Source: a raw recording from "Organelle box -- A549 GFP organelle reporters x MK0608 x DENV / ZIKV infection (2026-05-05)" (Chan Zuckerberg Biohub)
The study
Live A549 human lung adenocarcinoma cells carry one GFP organelle marker and one mCherry virus reporter. They are imaged in 3D every 6 h on a spinning-disk confocal, uninfected or infected, with MK-0608 (an inhibitor of viral genome replication) or DMSO vehicle.

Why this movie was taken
It is one of 16 fields of well G2, uninfected with DMSO, a control for the MK-0608 (G3) and Zika virus (G4) wells filmed with this marker. Top left: GFP-G3BP1, a stress granule marker. Top right: label-free phase, one plane. Bottom left: mCherry pAL17, a ZIKV translocation sensor; from general knowledge, such sensors are anchored in the endoplasmic reticulum and enter the nucleus when cut by viral protease. Bottom right: merge, GFP green, mCherry magenta. Four frames: 0, 6, 12 and 18 h after the first; 0.353 µm per pixel. GFP is a maximum projection that may not span the whole cell depth; whether mCherry is projected is not stated. Fluorescence is shown at gamma 0.7 with fixed contrast, and the brightest parts can saturate. Bleaching, drift and focus are uncorrected. Cells can move, divide or detach unseen between frames. Fields of one well may overlap and are not independent replicates.

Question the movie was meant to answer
Without virus or drug, how do the cells, G3BP1 and the sensor look, and does anything change over 18 h?

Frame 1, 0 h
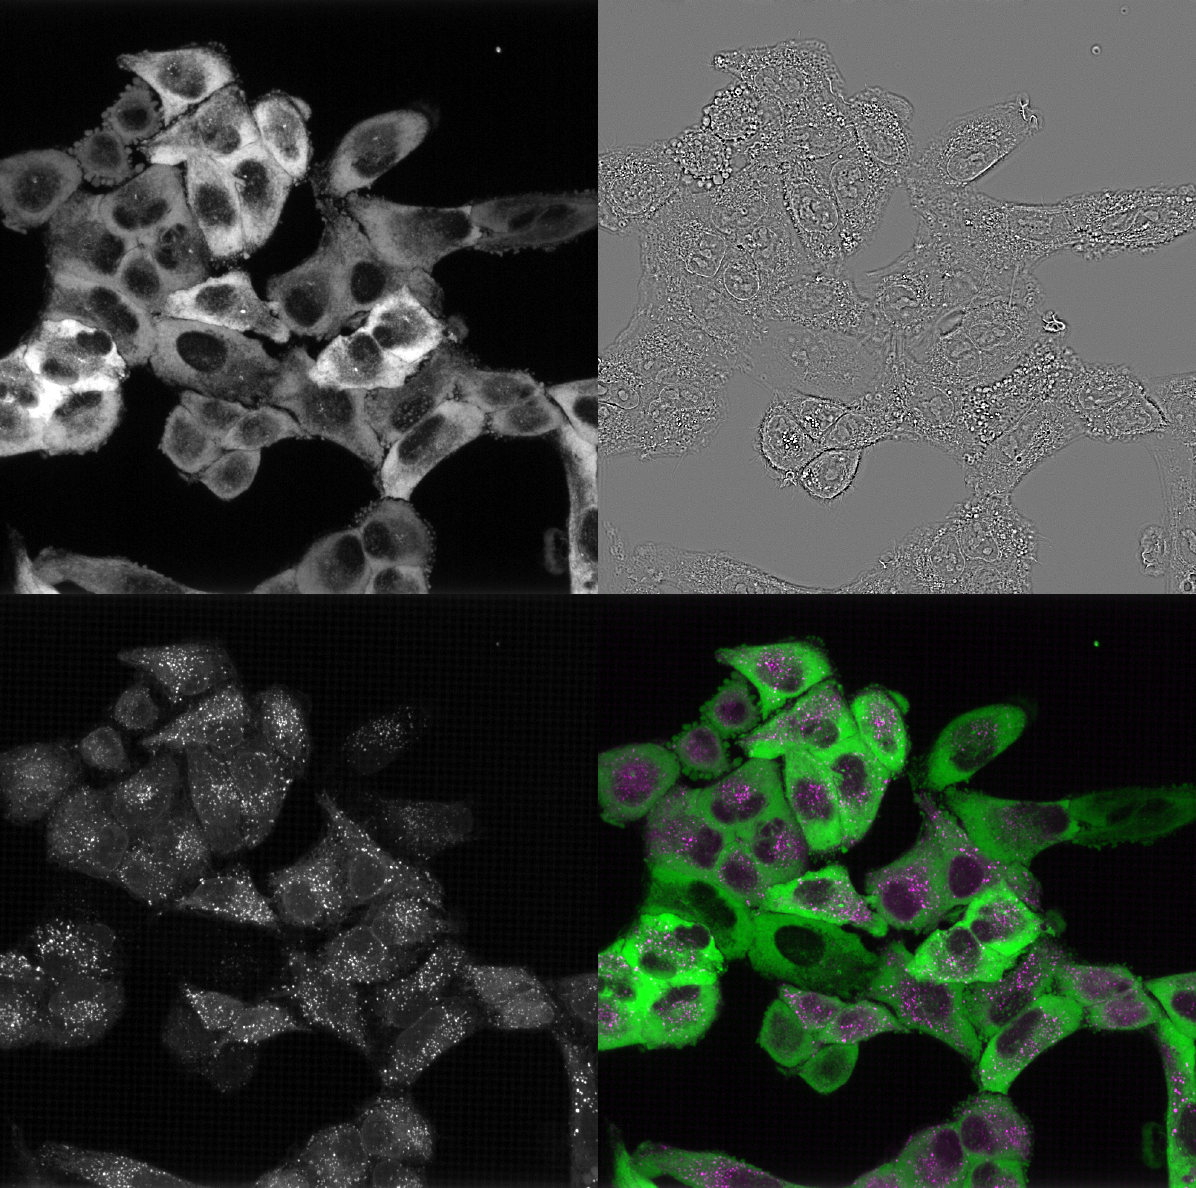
These uninfected A549 cells are living as flat epithelial islands that cover just over half of the field, and most look unstressed. G3BP1 is an RNA-binding protein that normally stays dissolved in the cytosol. When stress or viral RNA sensing halts translation, mRNA released from ribosomes lets it condense into stress granules. Here it fills the cytoplasm smoothly and is depleted from the nuclei, with only a few small bright foci in scattered cells; these could be tiny granules or other aggregates. Its level differs widely between cells, and neighbours often match, probably because they are sister cells with similar expression.

The sensor should stay tethered to the ER until Zika protease cuts it, so this well sets its uncut baseline. It shows many cytoplasmic puncta over a faint haze rather than a clear ER network; the puncta are possibly sensor accumulating in lysosomes, where mCherry resists degradation. Some cells carry almost none. In most sensor-positive cells the haze is about as strong over the nucleus as beside it, and it stands out in a rounded cell at the island's edge and a touching pair at the right. Without virus this may be out-of-plane cytoplasm, nuclear-envelope sensor or leaky sensor.

Two small, rounded cells touch each other and are covered in blebs. Both keep intact nuclei, G3BP1 and sensor, so they could be sisters finishing division or cells under stress as easily as dying ones. The next 18 h test whether this state holds.

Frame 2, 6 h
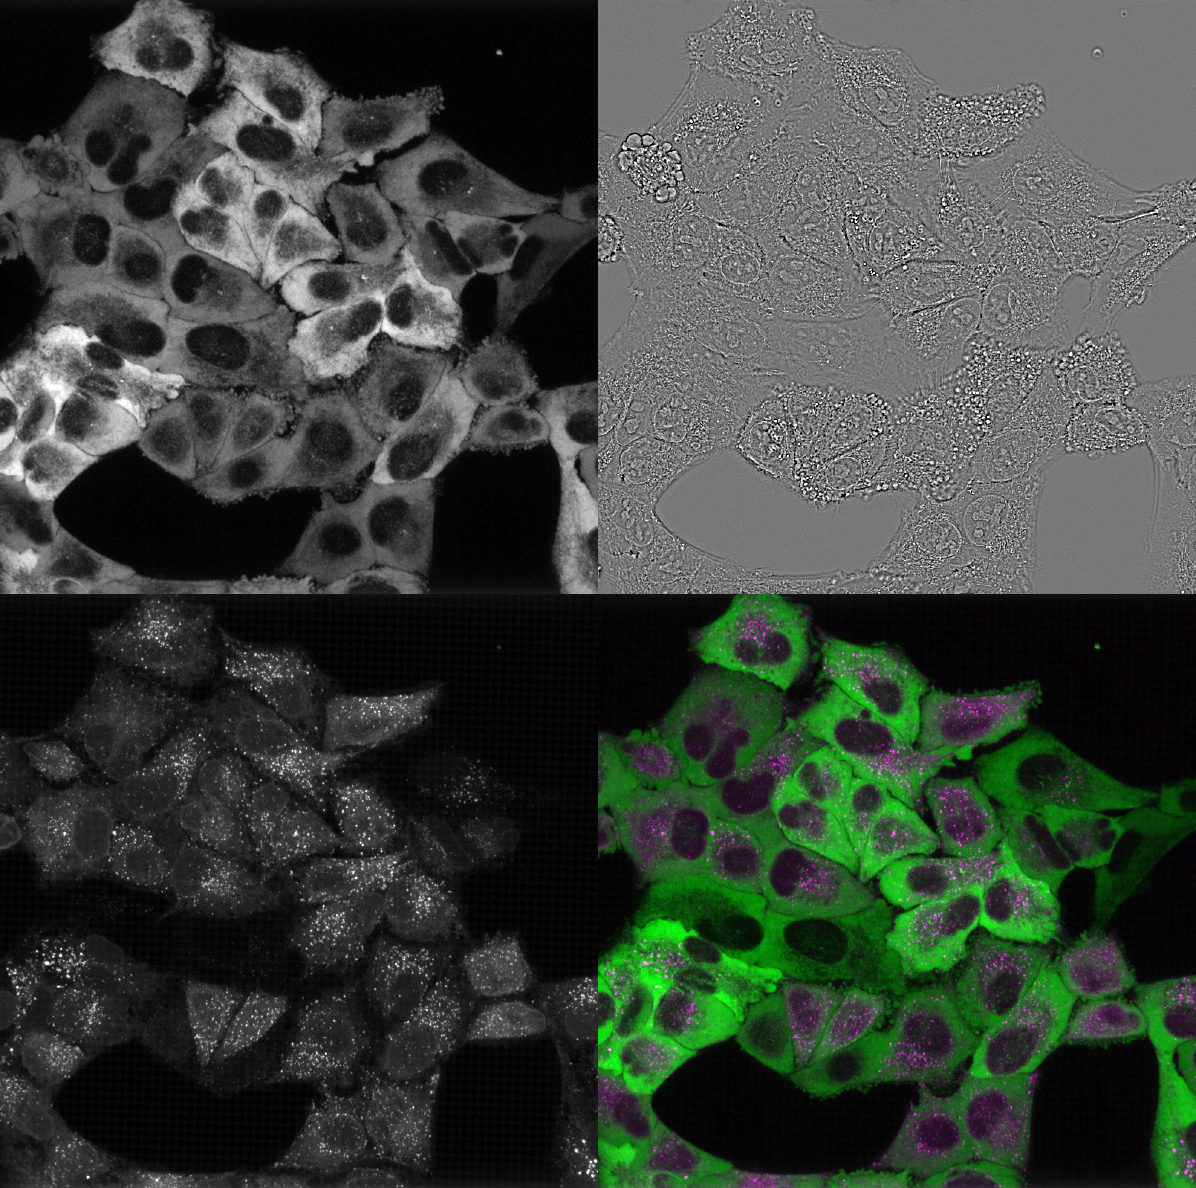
The island is growing toward confluence by spreading and rearranging, as unstressed A549 cells should; cell cover has risen from about 54% to 70% of the field. Cells have flattened and crawled into the gaps, and the lower cluster of four has joined its neighbours. More nuclei are in view, but with 6 h unseen, division cannot be separated from migration into the field. One broad upper cell appears to contain several nuclei or nuclear lobes, probably from faulty mitosis in this cancer line.

G3BP1 stays dissolved in the cytoplasm with only sparse foci, so there is no sign of a broad stress response. The sensor remains in cytoplasmic puncta over a haze that is about equally strong over the nuclei and beside them; faint rims around some nuclei fit a pool in the nuclear envelope, which is continuous with the ER. In the cluster of four, two cells still carry sensor and two almost none, suggesting stable expression differences.

Surface state is not uniform. A pair at the right has more blebs at its edges, yet it has not shrunk (its sensor-filled area is about 30% larger), and the diffuse sensor over its nuclei was already there at 0 h. A heavily blebbed cell, perhaps one of the earlier two, now has larger blebs but keeps its sensor and a G3BP1-poor nucleus, so blebbing here does not establish death.

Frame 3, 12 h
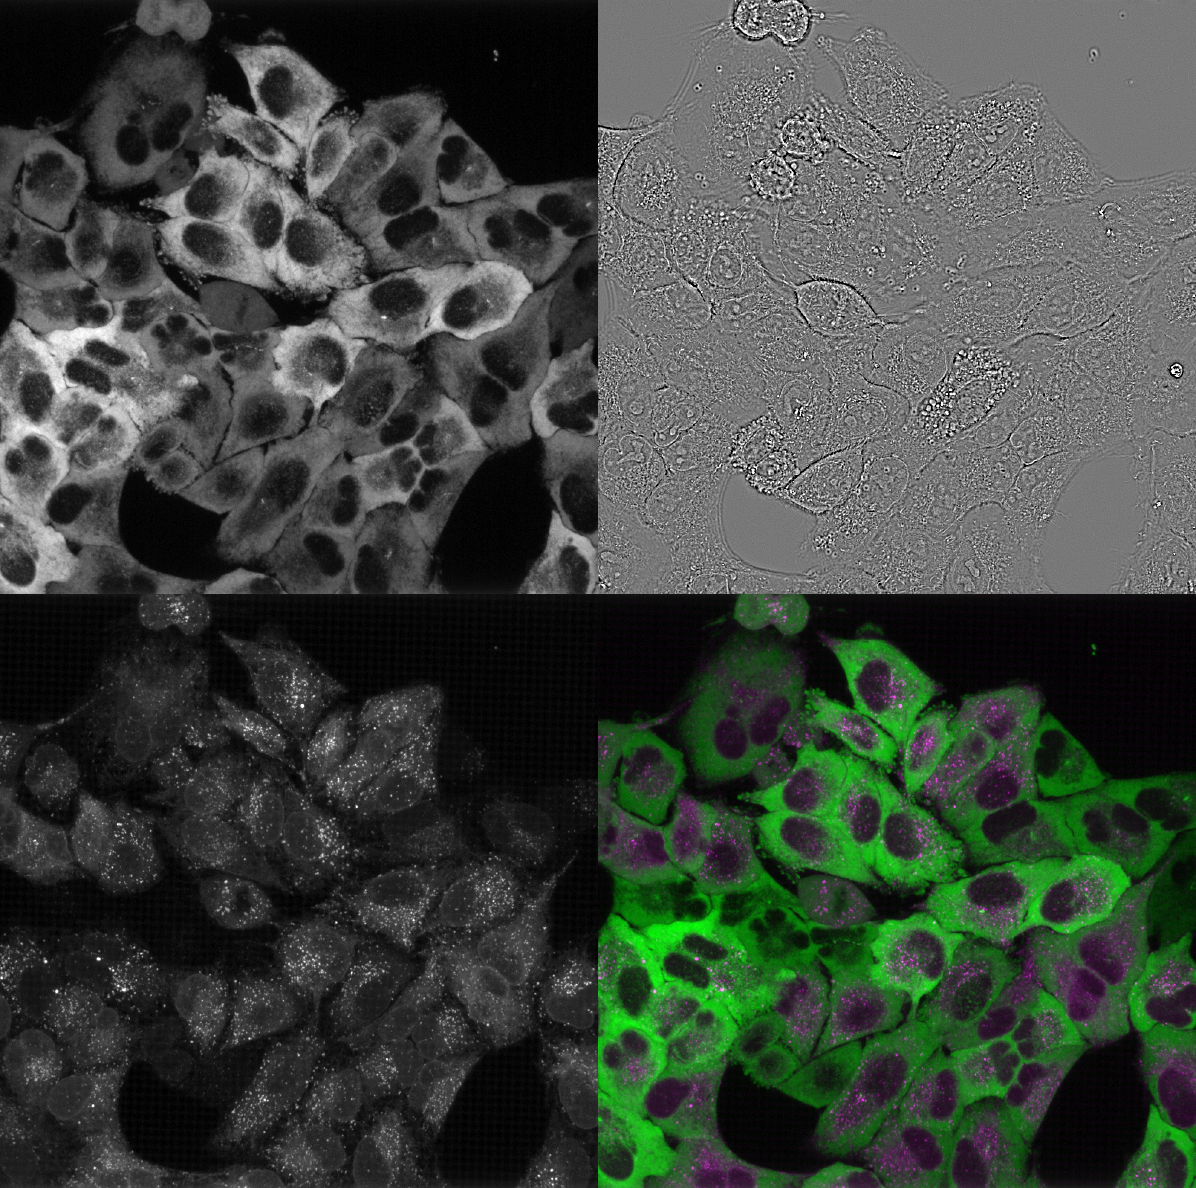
The control cells are now visibly dividing, so proliferation as well as spreading is filling the gaps. Near the centre, a lens-shaped cell is in mitosis, probably metaphase: G3BP1 fills it evenly except for a thin dark bar, where packed chromosomes exclude it, while sensor is missing from a wider central zone, as expected if ER and vesicles are kept out of the spindle. At the upper edge a rounded, two-lobed cell appears to be in cytokinesis. With the nuclear envelope broken down, neither has a clear nuclear void, so diffuse signal across a rounded cell need not mean sensor cleavage. Neighbouring cells with facing, lobed nuclei are probably recent sisters, though faulty mitosis could also produce such nuclei.

Two small, matched cells lying side by side near the lower-left gap carry almost no sensor, like the low-sensor cells there at 6 h. They are probably sisters, which would mean low sensor passes through division.

Elsewhere, G3BP1 stays dissolved with sparse foci, and the sensor stays mainly in cytoplasmic puncta. The blebbed right-hand pair has probably flattened: two smooth, broad cells nearby show similar diffuse sensor over their nuclei. The heavily blebbed cell's place also holds a smooth, intact cell, so its blebbing may have been reversible. Two other small rounded, blebbed cells lie close together with weak G3BP1, little or no clear nuclear void, and sensor puncta in both. They could be sisters leaving mitosis, since cells elsewhere bleb during division (PMC8065111), or stressed cells; neither is shown to be dying.

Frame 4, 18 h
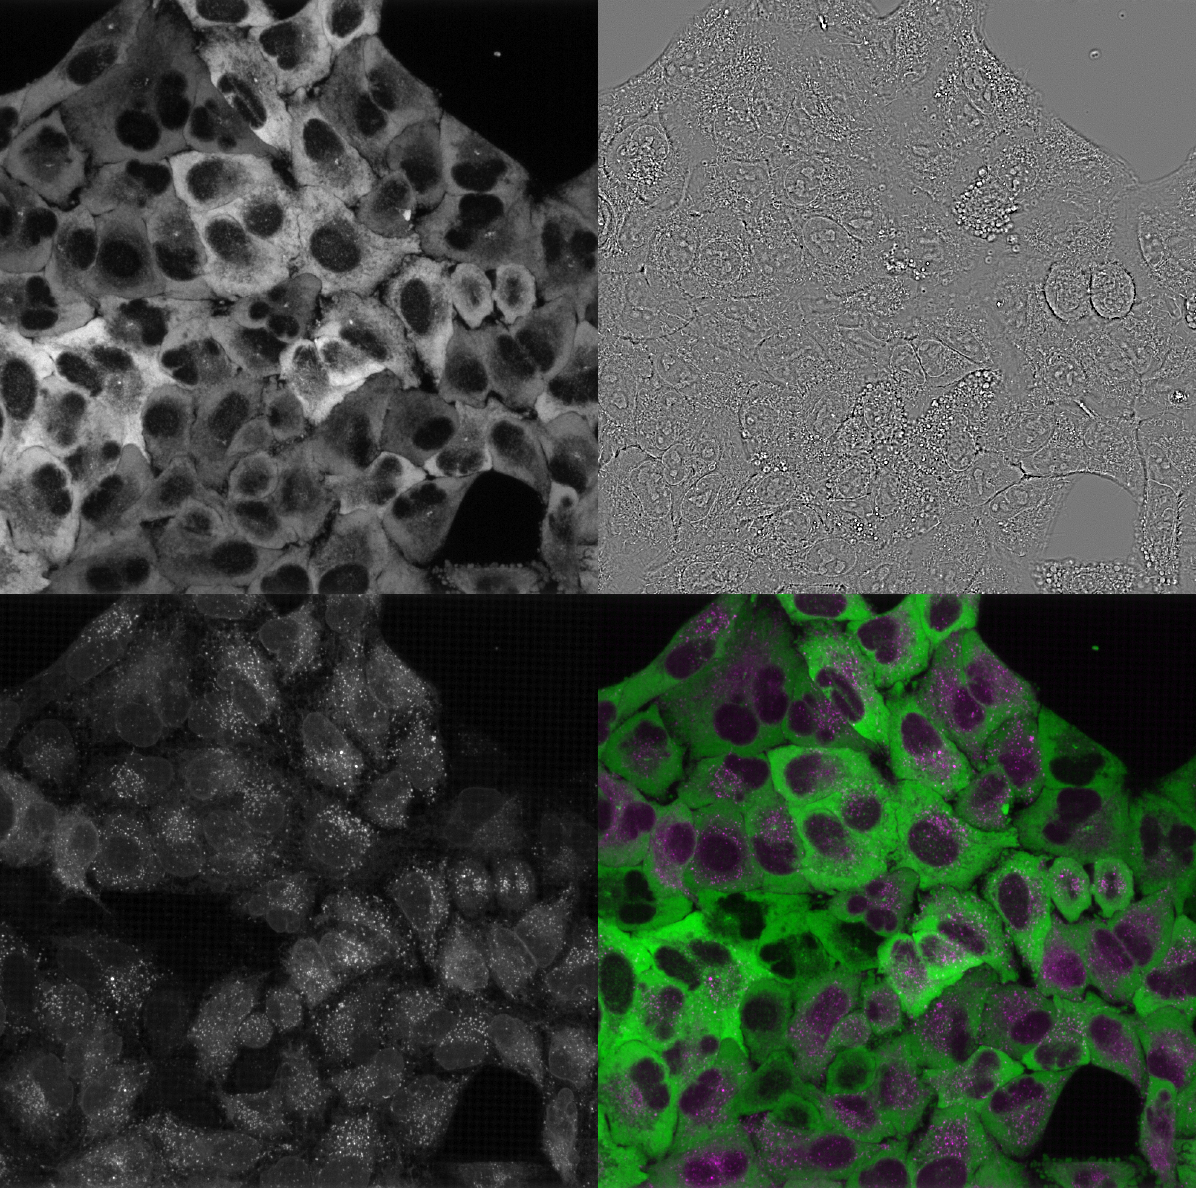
The uninfected monolayer is still proliferating and closing: cells have sealed the lower-left gap and narrowed the lower-right one, and now cover about 87% of the field, up from 77% at 12 h, with the main opening left at the upper right. Two rounded cells touching along a flat face, with matched G3BP1 and sensor, are probably newborn sisters in late telophase or early G1. Where the metaphase cell sat, a small G3BP1-poor cell appears to hold several nuclear lobes. It may be a product of that mitosis after faulty segregation, but low G3BP1 does not identify it, and a neighbour could have moved in.

A flat cell with weak G3BP1 and lobed nuclei now occupies the place of the two blebbed cells. Respreading after division would fit, as would their loss and replacement.

G3BP1 remains dissolved, apart from sparse foci and one bright clump at the margin of a heavily blebbed or vesiculated cell that still has a nucleus. Bright foci are rarer than at 0 h, so no stress response is building. The sensor stays in cytoplasmic puncta, with faint haze over nuclei about as strong as beside them, as at the start, so weak nuclear signal belongs to the uncut baseline. The brightest puncta have lost nearly half their contrast since 0 h while the haze has held steady. Sharing of long-lived puncta between daughters, bleaching of a slowly renewed pool, or focus could explain that. Over 18 h, growth changed far more than either reporter's distribution.

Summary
Uninfected A549 cells grow as spreading epithelial islands while both reporters stay near their resting state. G3BP1 remains dissolved in the cytoplasm unless halted translation frees mRNA for stress-granule assembly, and the sensor should stay ER-tethered until viral protease cuts it. At 0 h the islands covered about 54% of the field, with smooth cytoplasmic G3BP1, sparse foci and punctate sensor. By 6 h cells had flattened, spread and joined their neighbours (70%). At 12 h (77%) one cell was probably in metaphase and another appeared to be in cytokinesis. By 18 h (87%) a rounded pair looked newly divided and the lower-left gap had sealed, leaving a nearly continuous sheet open mainly at the upper right. Division, spreading and migration probably all contributed, but their shares cannot be separated at 6 h intervals. Some cells were blebbed or vesiculated throughout; smooth, intact cells later stood at several of those sites, so blebbing was probably often reversible, and no death was clear. No broad stress-granule response appeared, and the sensor stayed mainly cytoplasmic.

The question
Largely answered for this field. All four frames show the baseline: G3BP1 diffuse and depleted from nuclei, sensor mainly in cytoplasmic puncta, and strong differences between cells in both. The clear change is growth. Sensor haze over the nucleus stayed about equal to that beside it (median ratio 1.0 to 1.2), and bright G3BP1 foci became rarer. In two Zika-infected fields of the same experiment, the nuclear ratio instead rose to about 2 to 4 by 18 h and many cells gained bright G3BP1 granules, so both reporters can respond and the quiet here is informative. The brightest sensor puncta lost nearly half their contrast over 18 h while the haze held; three sibling uninfected fields did the same, so the drift is part of the baseline (dilution by division, bleaching or focus). Diffuse signal in rounded or mitotic cells must be allowed for when scoring infection. Brief granules between frames would be missed, and fields of one well cannot show well-to-well variation or a DMSO effect.

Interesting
1. Many cells carry lobed or multiple nuclei (0 to 18 h), and the probable metaphase site at 12 h appears to hold a multilobed cell at 18 h. Faulty mitosis is plausible (moderate confidence; low for that cell); imaging light could add to it but cannot explain those present at 0 h unless cells were imaged before. Test: a histone marker filmed every few minutes, with unlit controls and parental cells.

2. Some G3BP1-positive cells nearly lack sensor, in neighbouring groups at every time, including a probable sister pair at 12 h. Inherited silencing or absent sensor could make infection unreadable there (heterogeneity: high confidence; cause: low). Test: sort the low cells, regrow them, measure sensor DNA and RNA, then infect and co-stain viral antigen.

3. The sensor is mostly punctate rather than a clear ER network. Lysosomal turnover could leave mCherry behind, since mCherry persists in lysosomes and can be cut from its fusion partner there (PMC3931630), or the sensor could aggregate (pattern: high confidence; cause: low). Test: co-image LAMP1 and SEC61B, immunoblot for free mCherry, and see whether lysosomal protease inhibitors alter the puncta.

